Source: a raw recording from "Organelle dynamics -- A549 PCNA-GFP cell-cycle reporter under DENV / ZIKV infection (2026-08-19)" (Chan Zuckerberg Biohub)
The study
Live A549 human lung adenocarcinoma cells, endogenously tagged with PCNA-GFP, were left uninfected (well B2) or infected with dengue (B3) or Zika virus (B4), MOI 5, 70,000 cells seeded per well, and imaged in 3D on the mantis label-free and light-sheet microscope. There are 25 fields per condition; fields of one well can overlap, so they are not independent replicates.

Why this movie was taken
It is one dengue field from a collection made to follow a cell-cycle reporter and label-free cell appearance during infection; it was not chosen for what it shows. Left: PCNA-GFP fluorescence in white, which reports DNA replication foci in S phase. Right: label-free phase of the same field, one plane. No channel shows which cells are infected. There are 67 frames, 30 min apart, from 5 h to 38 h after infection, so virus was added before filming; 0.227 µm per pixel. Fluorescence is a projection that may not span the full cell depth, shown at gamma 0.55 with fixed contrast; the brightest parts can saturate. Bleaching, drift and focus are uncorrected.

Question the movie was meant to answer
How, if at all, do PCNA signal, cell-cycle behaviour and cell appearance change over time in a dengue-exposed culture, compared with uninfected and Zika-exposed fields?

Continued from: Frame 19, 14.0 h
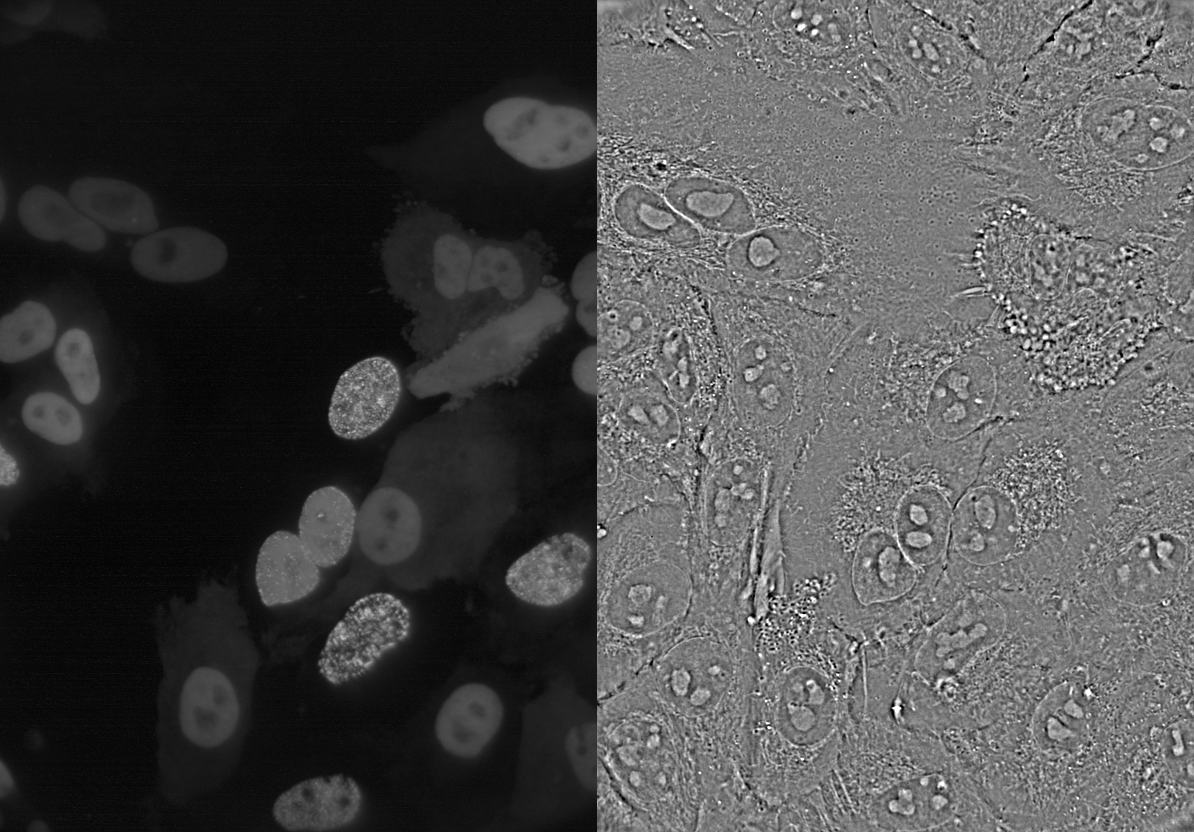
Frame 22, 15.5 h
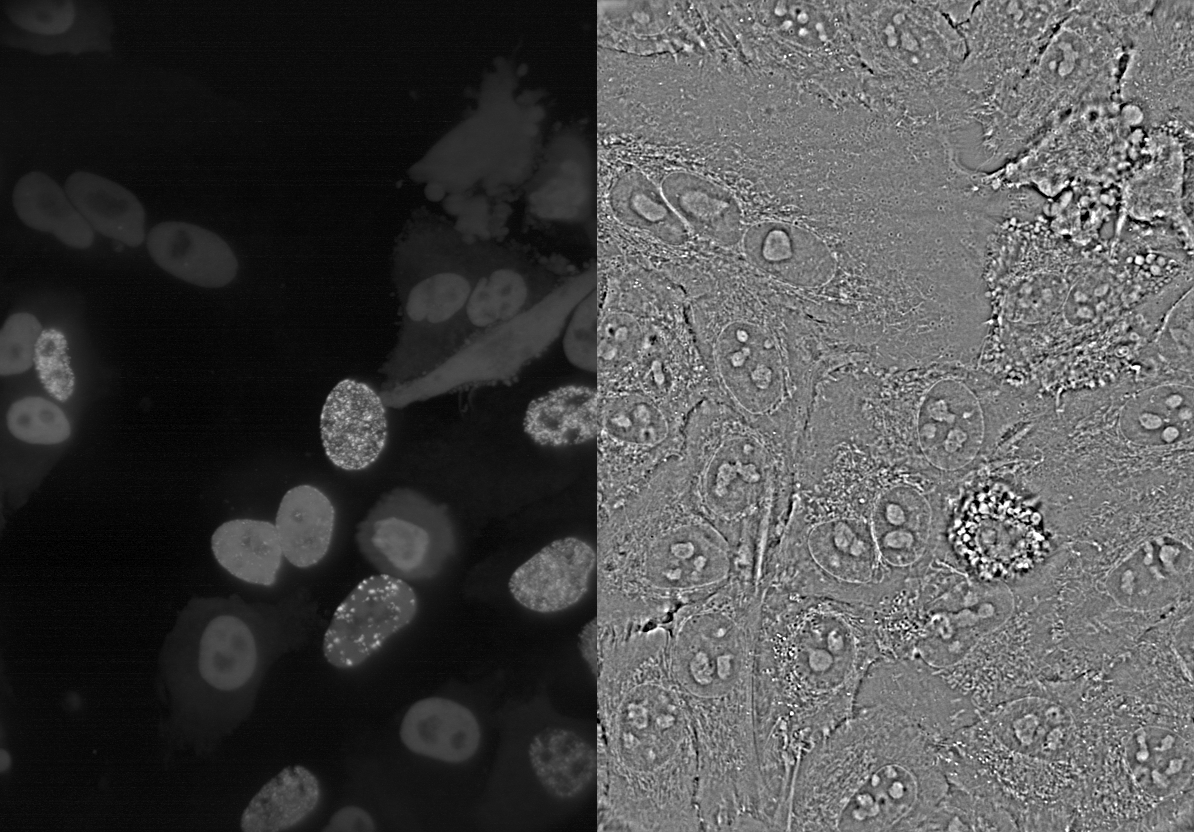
The uppermost cell ends its prolonged G2 and divides. Its PCNA is still nuclear at 14.5 h; by 15.0 h the cell is round with PCNA throughout, crossed by a faint dark band that is probably the chromosome plate excluding PCNA, and by 15.5 h two blebbing bodies are re-spreading. One body already shows a brighter, nucleus-like centre; the other shows none. G2 lasted about 3.5–4 h, so it was slow but not arrested.

The cell touching the pair, which is the upper daughter born at 6.5 h, collapses between 15.0 and 15.5 h. Its broad cytoplasm shrinks around an angular nucleus, and phase shows a dense granular ring. Because PCNA stays enriched in the nucleus and had shown no S-phase foci in about 9 h, this is probably death or acute retraction in G1 rather than mitosis; a dengue cause cannot be shown.

S-phase entry continues: one nucleus of the left-hand trio gains foci by 14.5 h, and a smooth right-edge nucleus by 15.0 h. Below the pair, late-S clusters peak at 15.0 h, then thin to a few foci over diffuse PCNA as replication finishes. The slow post-mitotic cell elongates, still without clear nuclear PCNA.

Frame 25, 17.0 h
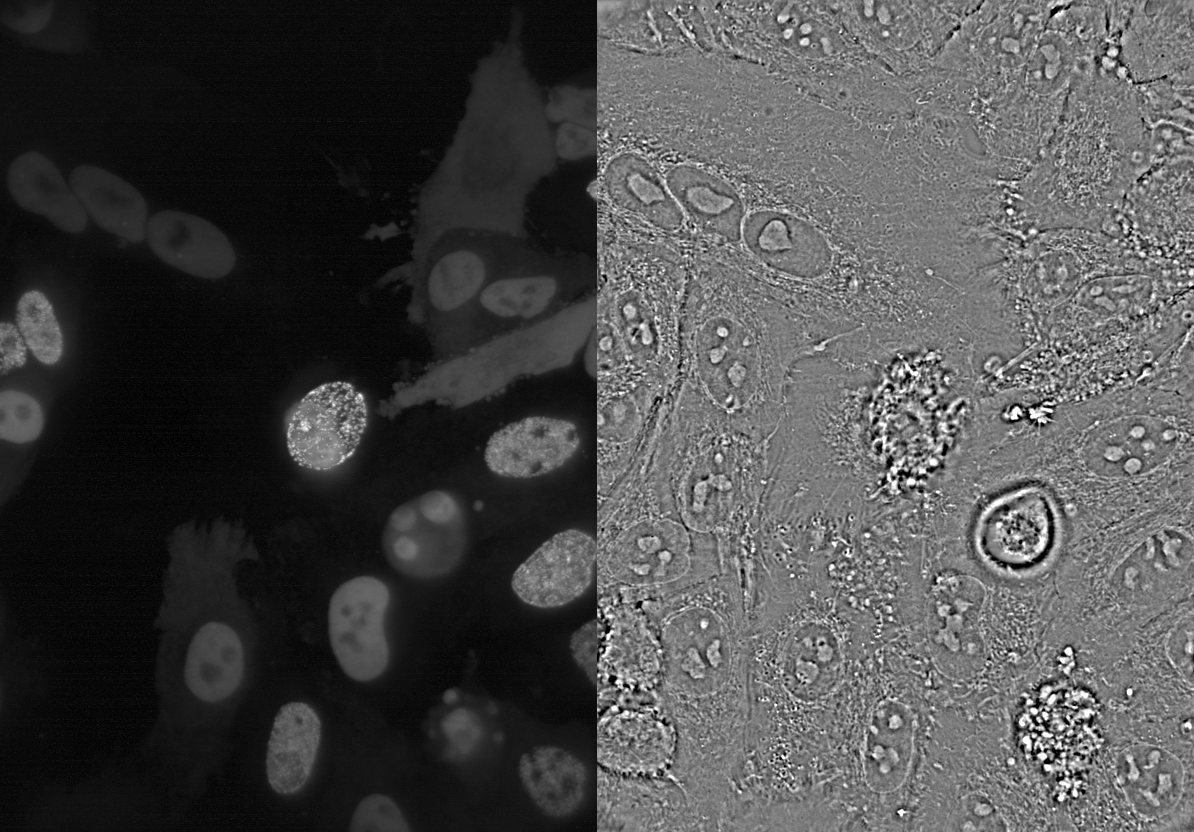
Death now accompanies cycling. The collapsed cell beside the pair proves apoptotic-like: its nucleus breaks into PCNA-containing bodies by 16.0 h, and it is rounded with three such bodies by 17.0 h. Lower right, a cell with smooth nuclear PCNA follows, its nucleus shrunken by 16.5 h and surrounded by PCNA-filled blebs by 17.0 h. Such clustered death could reflect infection, stress or paracrine signals; this field alone cannot say.

The touching pair's granular margin encloses both nuclei at 16.5 h, strengthening the binucleate reading. By 17.0 h they have left their position, and smooth bodies overlie the late-S nucleus above, where phase shows a contracted granular mass. Probably this cell collapsed onto its neighbour, though mitotic rounding is not excluded.

The uppermost cell's daughters spread unequally. One holds two closely stacked or lobed nuclei rich in PCNA; the other keeps PCNA throughout and shows only a granular organelle mass where a nucleus should be. Probably both chromosome sets went to one daughter, leaving the other anucleate. Below, the late-S nucleus reaches G2 by 16.0 h. A second left-hand nucleus starts S then, and a lower-left cell with scarcely detectable PCNA probably divides.

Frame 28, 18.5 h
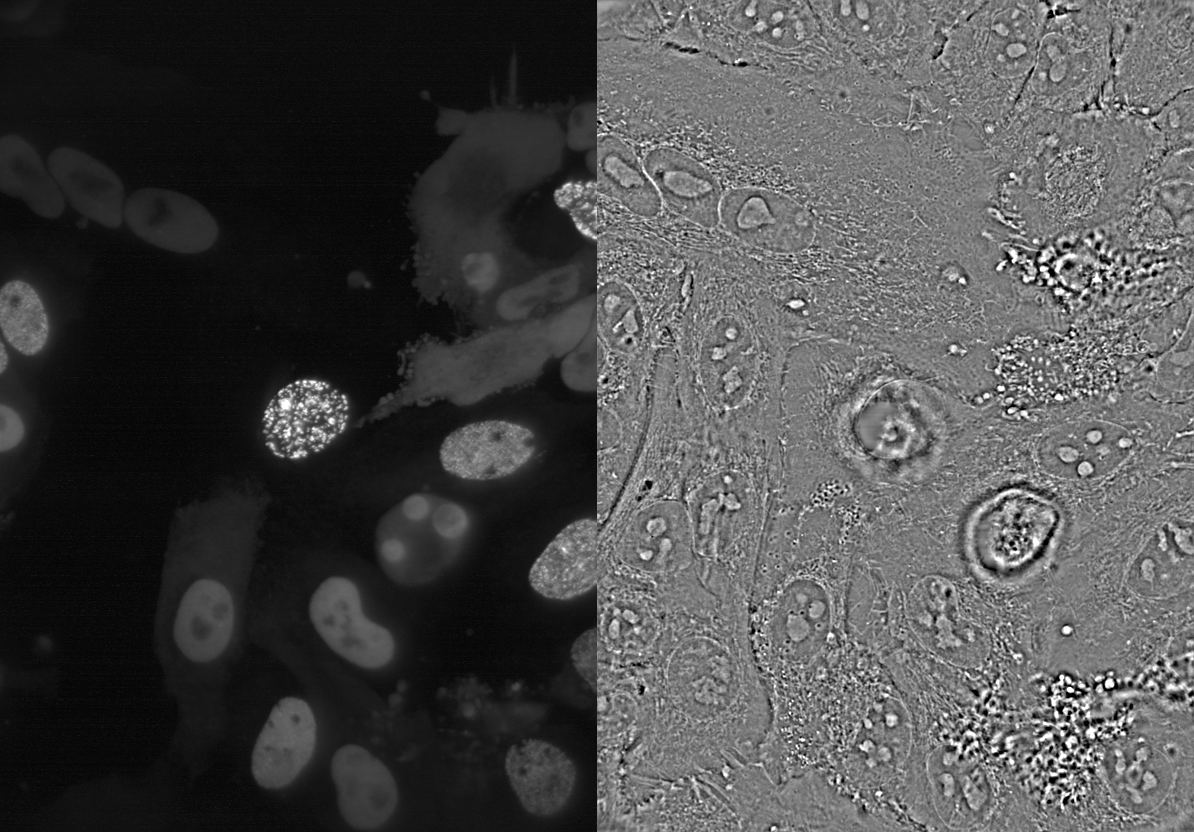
Death spreads while DNA replication continues beside it. The pair's cell was dying, which makes mitotic rounding unlikely: by 17.5 h it slides off the late-S nucleus as a condensed PCNA body in a blebbing, granular mass, and by 18.0 h most of its PCNA signal is gone, probably through membrane leakage or lifting out of the imaged depth. The replicating nucleus beneath survives, its foci growing larger and brighter. The lower-right dying cell disperses into faint fragments, whereas the three-body apoptotic-like cell stays rounded.

A further cell, probably one of the central daughters, joins them: its nucleus becomes lobed at 18.0 h and compact by 18.5 h, inside a newly contracted granular cell. Dengue, stress or light exposure could each contribute.

The bottom nucleus loses its fine foci by about 17.5 h and stays bright and smooth, suggesting entry into G2. The low-PCNA cells at the lower left re-flatten, supporting their division.

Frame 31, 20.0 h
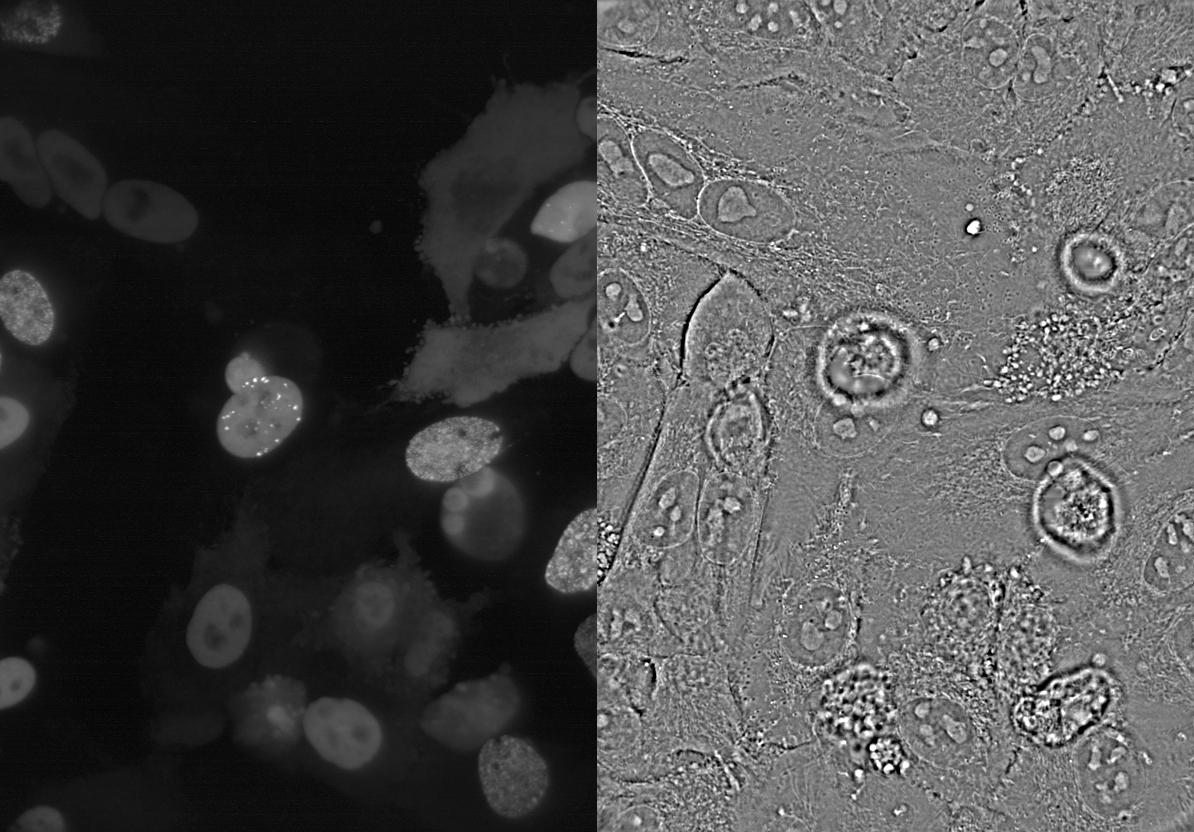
Division and death again run side by side. The cell that reached G2 by 16.0 h enters mitosis: its kidney-shaped nucleus gives way to whole-cell PCNA by 19.0 h, two daughters lie side by side at 19.5 h, and by 20.0 h they re-spread with blebbed margins, one showing a faint nucleus. Its G2 lasted about 3 h, so it was not arrested. Two low-PCNA cells on the left also divide: one shows a plate-like band in phase at 19.5 h, probably metaphase, and is flat again by 20.0 h, while another contracts at 19.5 h and is two bodies by 20.0 h.

The neighbouring smooth-nucleus cell below, probably in G2 too, dies instead. It contracts into granules around a shrunken nucleus by 19.0 h, and its PCNA is faint and fragmented by 20.0 h. The likely central daughter also fragments and rounds.

The late-S nucleus beside the dead pair's remnant completes replication: large clusters persist at 19.5 h, but only peripheral puncta over diffuse PCNA remain at 20.0 h. Having carried foci since filming began, it took at least 14.5 h over S phase. A right-edge nucleus made this change by 19.5 h. Contact with dying neighbours therefore has not stopped S phase; infection status remains unknown.

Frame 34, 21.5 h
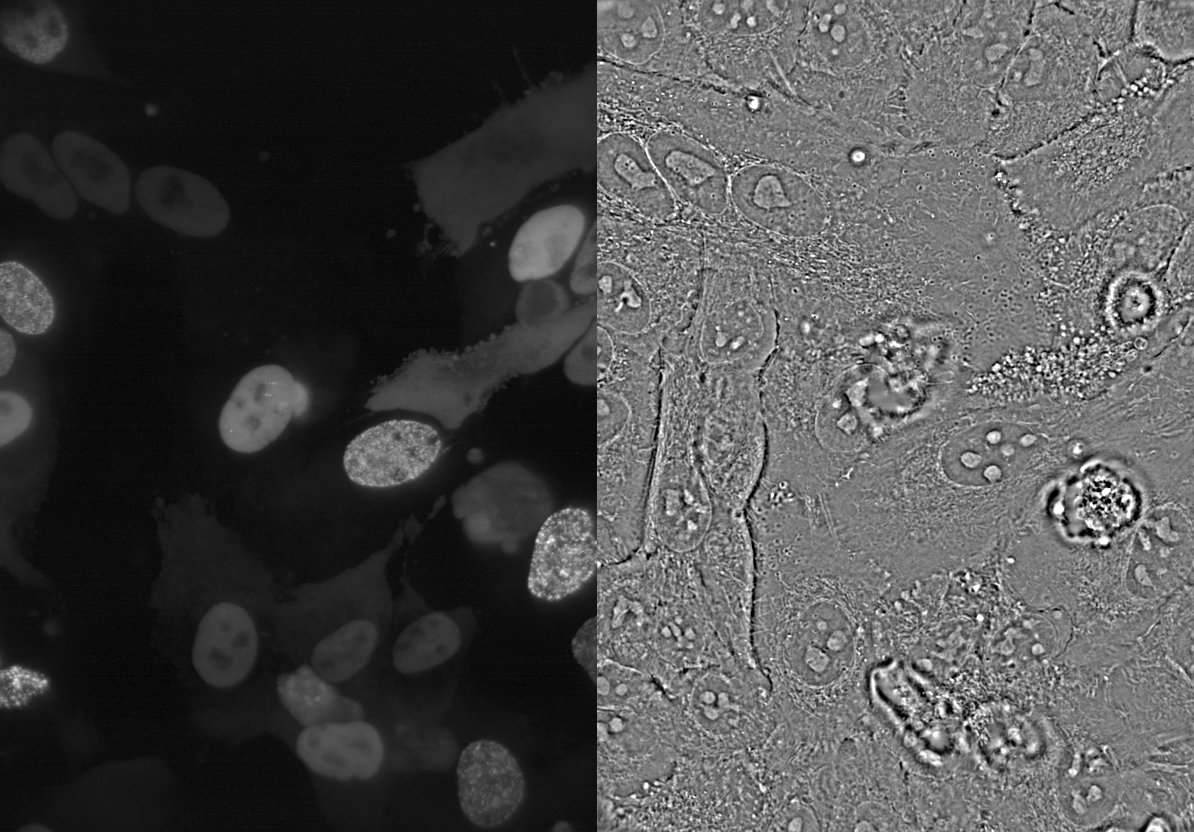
Two cells settle into G2 while new daughters rebuild nuclei. The nucleus under the dead pair's remnant drops from scattered peripheral puncta to a few specks by 20.5–21.0 h, as its last clamps unload, and the bright right-hand nucleus also loses its remaining puncta. The daughters born around 19.5 h show nuclear PCNA by 20.5 h, sharpening by 21.5 h, while much stays cytoplasmic. They recover far faster than the two blebbed, sheet-like cells at the right, where neither PCNA nor phase shows a nucleus. These two are not sisters: the lower comes from the mitosis that rounded at 8.0 h, the upper from the uppermost cell's division at 15.0–15.5 h. Phase shows only a granular organelle mass in the upper one, so it is probably anucleate after unequal chromosome segregation; the same is possible for the lower.

Replication continues beside dying cells: the nucleus next to the three-body corpse sharpens its foci, probably moving through mid-S, and the upper-left one gathers coarser clusters.

The three-body cell changes from a smooth sphere to a shrunken granular mass as its PCNA fades, suggesting secondary membrane rupture after apoptosis. The lower-right dead cell loses nearly all its signal. Still, no death can be assigned to dengue.

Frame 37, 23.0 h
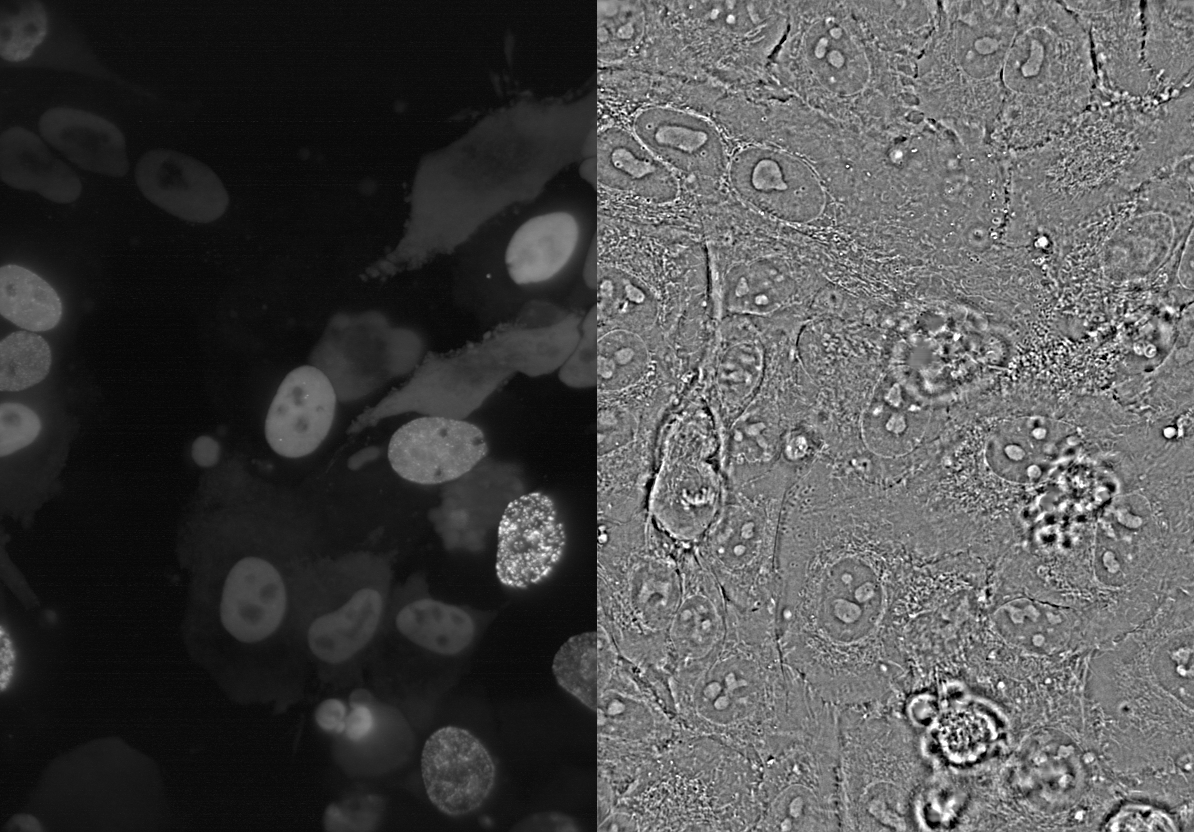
Another cell dies while its neighbours finish replication. At the lower centre, a smooth oval nucleus beside an already condensed one becomes lobed at 22.0 h as its cytoplasm contracts onto retraction fibres. By 22.5–23.0 h, compact PCNA-rich bodies lie in or on a rounded, blebbing cell, an apoptotic-like sequence lasting about an hour. Their crowding makes it uncertain which nucleus produced each body. The three-body corpse loosens into granules, consistent with continuing breakdown.

Two S-phase nuclei unload most clamps: the upper of the left-hand ones and the central one below the sheet-like cells are largely diffuse by 22.0 h, keeping only small puncta, so both probably approach G2. The right-hand nucleus instead gathers larger, brighter late-S clusters.

At the left in phase, a cell with scarcely detectable PCNA narrows, shows a plate-like band at 22.5 h and a waisted body at 23.0 h, probably metaphase then cleavage. The sheet-like cells still lack clear nuclear PCNA, strengthening the case for a persistent abnormality, though its cause is unknown.

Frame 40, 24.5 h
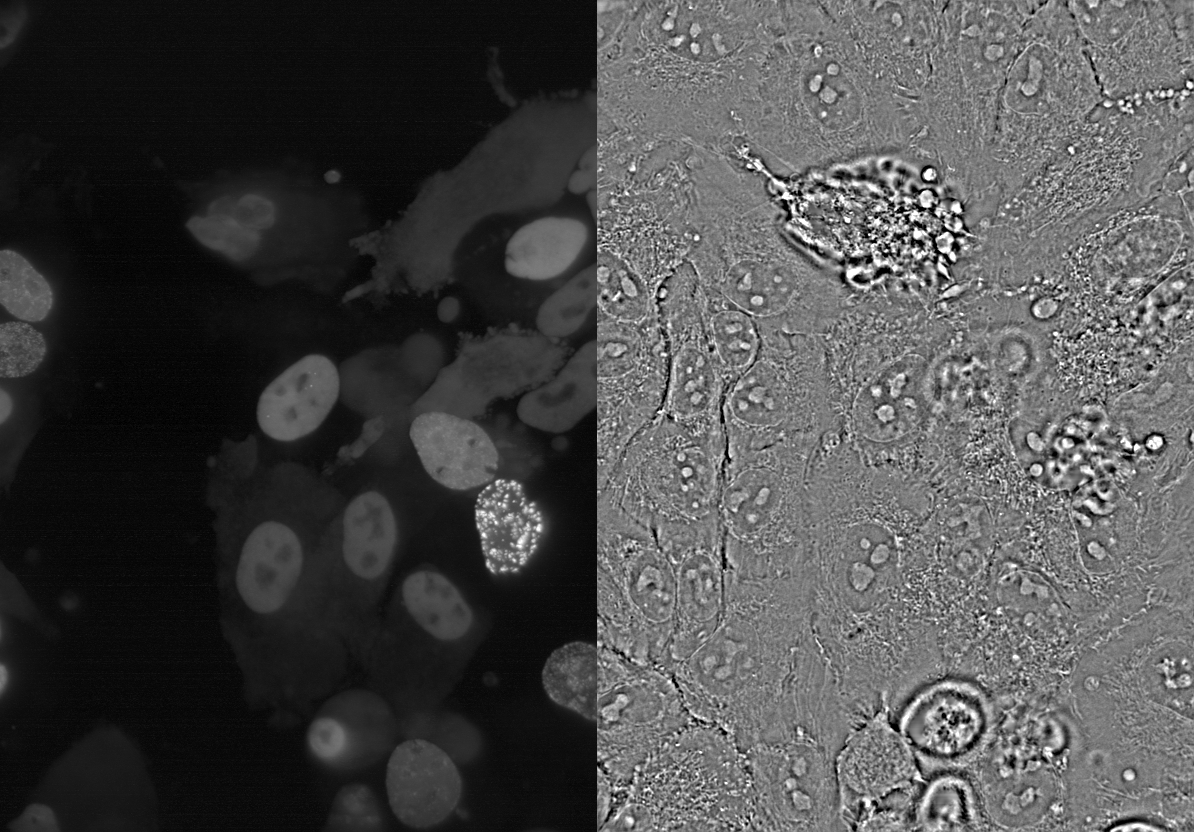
The four-nucleus group from the first note collapses as one multinucleate cell, which settles the earlier doubt: its nuclei share one cytoplasm. The upper-left nuclei are spread out at 23.0 h; by 23.5 h they are bunched to one side of a single rounded, granular cell ringed by retraction fibres. By 24.0 h they form a tight cluster of PCNA-containing bodies in a coarsely granular mass, and by 24.5 h the cell is elongated with a tail. Death is likely but not yet certain; how it became multinucleate, and whether dengue is involved, are unknown.

Replication continues nearby. The right-hand nucleus's foci become sparser and brighter, deeper into late S. The bottom nucleus loses its patchy foci between 24.0 and 24.5 h without passing through large late-S clusters, so it may be entering G2 or may have unloaded its clamps before replication was complete. The low-PCNA cell at the left re-flattens, with nuclei visible in phase, supporting its division. The lower-central apoptotic-like cell draws in its blebs and becomes a smooth sphere, with one condensed PCNA body remaining prominent.

